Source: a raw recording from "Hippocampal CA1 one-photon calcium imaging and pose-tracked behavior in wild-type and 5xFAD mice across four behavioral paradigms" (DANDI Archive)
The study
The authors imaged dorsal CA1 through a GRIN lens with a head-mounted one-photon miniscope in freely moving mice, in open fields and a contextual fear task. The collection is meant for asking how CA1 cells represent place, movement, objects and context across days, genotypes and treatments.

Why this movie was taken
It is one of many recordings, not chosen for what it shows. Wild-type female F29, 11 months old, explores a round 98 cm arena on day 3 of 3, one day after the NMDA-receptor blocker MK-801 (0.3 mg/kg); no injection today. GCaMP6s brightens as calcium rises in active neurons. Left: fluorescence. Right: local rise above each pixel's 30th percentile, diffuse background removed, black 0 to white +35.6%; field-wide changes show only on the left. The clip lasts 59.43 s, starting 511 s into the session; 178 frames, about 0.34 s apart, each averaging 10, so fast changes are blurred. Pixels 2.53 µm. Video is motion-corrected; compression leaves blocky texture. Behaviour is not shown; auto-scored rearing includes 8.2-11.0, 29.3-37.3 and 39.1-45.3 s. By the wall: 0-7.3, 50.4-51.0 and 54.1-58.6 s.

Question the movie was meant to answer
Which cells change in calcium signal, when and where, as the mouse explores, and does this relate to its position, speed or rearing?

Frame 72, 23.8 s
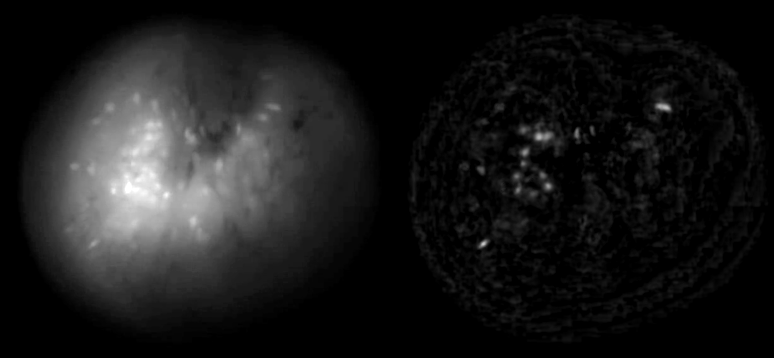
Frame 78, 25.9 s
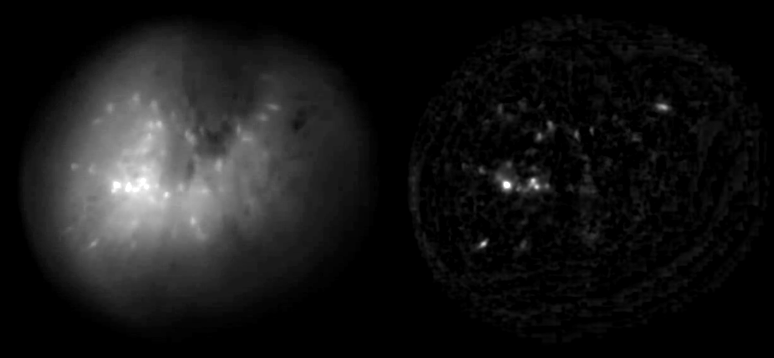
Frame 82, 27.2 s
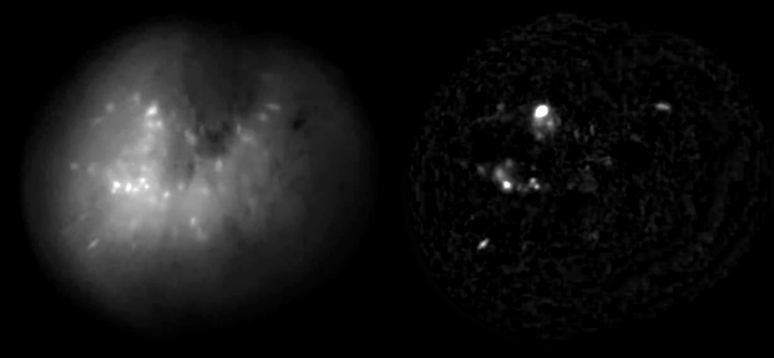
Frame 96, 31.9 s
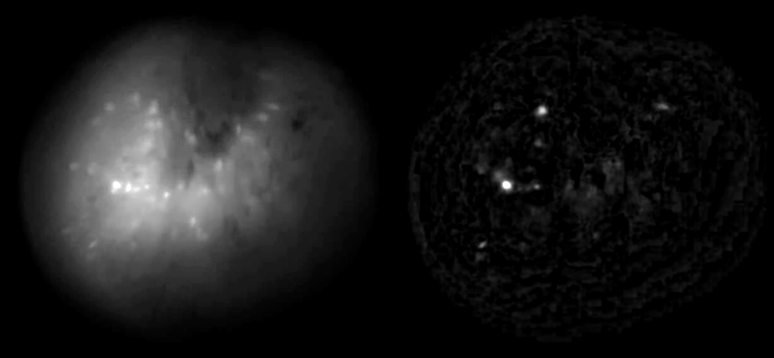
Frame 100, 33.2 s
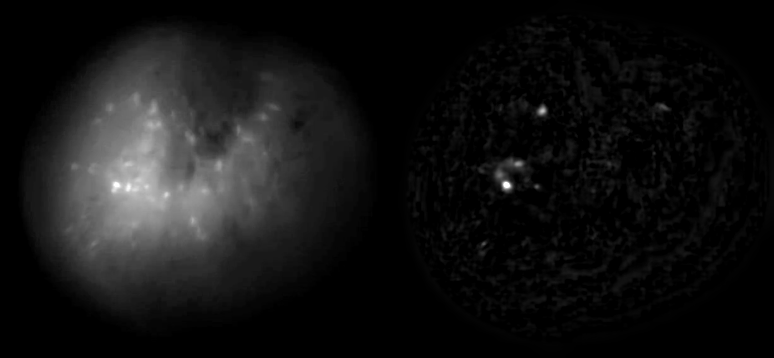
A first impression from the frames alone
The two broadest co-activations, about 35 s apart, appear to re-recruit some of the same neurons. The frames show that the compact upper-band soma standing out at 59.4 s lies, by eye, at the same place as one that brightened at 23.8 s. The second upper-band source on its inner side at 59.4 s matches the one that joined at about 25.2 s. In the cluster, two inner sites at 59.1-59.4 s also match sites lit at 23.8 s, although the lower one was already active from about 55.4 s and is not a clean new recruit. Other cells differ: the outer arm of the cluster at 23.8 s is not lit at 59.4 s, so this is partial reuse. The notes treat the events as alike only in breadth and speed. Inference: a partly fixed set of cells may be driven by movement or shared input even though the wall context differs (away from the wall, then just off it). Simpler explanations are that these cells are highly excitable or brightly labelled and join any strong drive, or that they share a place field.

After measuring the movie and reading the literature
Same hippocampal cells light up together twice
In one minute of recording from one mouse's hippocampus, eight of the ten cell-like spots that brightened at the end had also brightened together about 35 seconds earlier, more than chance predicts; why they did so could not be tested, though a return to a similar place or action is the simplest guess.

Three tests that the claim would need could not be met. Position, heading and full-session traces are absent, so cause is untested. The same group was not established in the only other movie of this mouse (p=0.06 at best with rates kept). True demixing was not run.

What is seen is narrower and solid. Of ten spots recruited in the last four frames, eight had been recruited 35 s before, among 16 of 87. Shifting each cell with its rate kept gives about 1.6; rate-matched draws give 2.0. The clearest cell, a compact upper soma, has just two onsets in the minute, frames 72 and 178, with the same footprint. Four of the eight spots are uncertain in identity or weak at the end; without them the overlap is 4 of 6, still above 0.8 expected (p=0.0035). Searching all window pairs picks this pair every time, with corrected p from 0.005 to 0.05.

Could processing have made it? Motion is at most 0.2 px. Traces come from the left panel, not the background-subtracted right one. Spots found without using either event still overlap 7 of 9; removing the last frame leaves 4 of 4; tighter surround correction leaves 6 of 10; shifting neighbours together leaves p<0.001. Clipping affects two cluster spots (one fully clipped at the end) and averaging ten frames hides order, so sequence is not claimed. The excerpt cuts off the second event. The reader's "two broadest" is not exact: an earlier burst recruits more.

High excitability and brightness do not account for the overlap. Speed alone does not: three fast bins by the wall give no onsets in these cells. Rearing alone does not: seven other rearing starts recruit at most one. Field-wide brightening alone does not: seven other rises recruit one or two. The events fall at the two fastest middle-zone bins, but this is a post hoc match to two events, and slower middle-zone movement did not recruit the group. My inference, about 60%, is recurrence of place, heading or act acting on cells with shared tuning. An internally organised assembly remains possible.

Comparable recurrence passes in two of five other movies and fails in three. The nearest opened paper, PMC10842170, already shows that second-scale CA1 coactivity is partly kept and informative beyond place tuning. Only this instance is new, so interest is low.

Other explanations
1. Internally organised assembly partly independent of place. For: overlap above chance. Against: day-2 grouping fails with rates kept (p=0.06-0.45), and seven of the eight also fire outside the two events. Not testable without position. About 18%.
2. Movement or arousal drive alone. For: both events coincide with speed and field brightening. Against: frames 3-24 by the wall, three bins at 7-8 cm/s, 0 of 8 onsets while other cells make 30; seven other field-wide rises up to 15.8 units recruit 1-2 of 8. About 8%.
3. Excitable or bright cells. Against: rate-matched expectation 2.0; local contrast spans the 8th-95th percentile. About 4%.
4. Neuropil, motion or display artefact. For: some inner-cluster spots lie in diffuse glow and two are clipped. Against: motion at most 0.2 px, survival of tight-surround, field and ratio controls and removal of uncertain spots. As sole cause about 4%.
5. Chance pair chosen from many: search-corrected p 0.005-0.05. About 6%.

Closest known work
Nearest, opened in passages: PMC10842170. Same: one-second-scale coactivity of CA1 cells in calcium imaging of mice, measured over cell pairs, tends to be kept across sessions and still decodes the environment after place tuning is removed. Differs: many sessions and position correction; here one pair of events in a minute with no position. What is left as new: only this instance, nothing in principle.
PMC12517686 (opened in passages): synchronous CA1 ensembles in locomotion and immobility. Differs: voltage imaging, about 25 ms windows, theta-locked, novel track.
PMC8775446 (opened in passages): miniscope CA1 imaging in freely exploring mice; place cells tune within minutes and population activity reconstructs the maze. Makes shared tuning plausible; does not test repeated co-activation.
PMC12933062 (abstract only): tests spatial clustering of CA1 place fields and reports no topography.
PMC11592077 (abstract only): MK-801 and CA1 calcium in an open field; different question.

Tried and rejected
Rise-pattern correlation over all lagged pairs: the end resembles frames 70-73 best among earlier times (r 0.57) but the clip-wide maximum (0.75, another pair) equals its shift null. Preserved order: p 0.05-0.10 at 0.34 s sampling, not claimed. Same group on day 2: not established. Rearing as the common trigger: seven other rearing starts recruit 0-1 of 8. Drug effect: no consistent pattern. First motion script failed and was rerun. CNMF-E demixing was not run; surround subtraction was used instead.

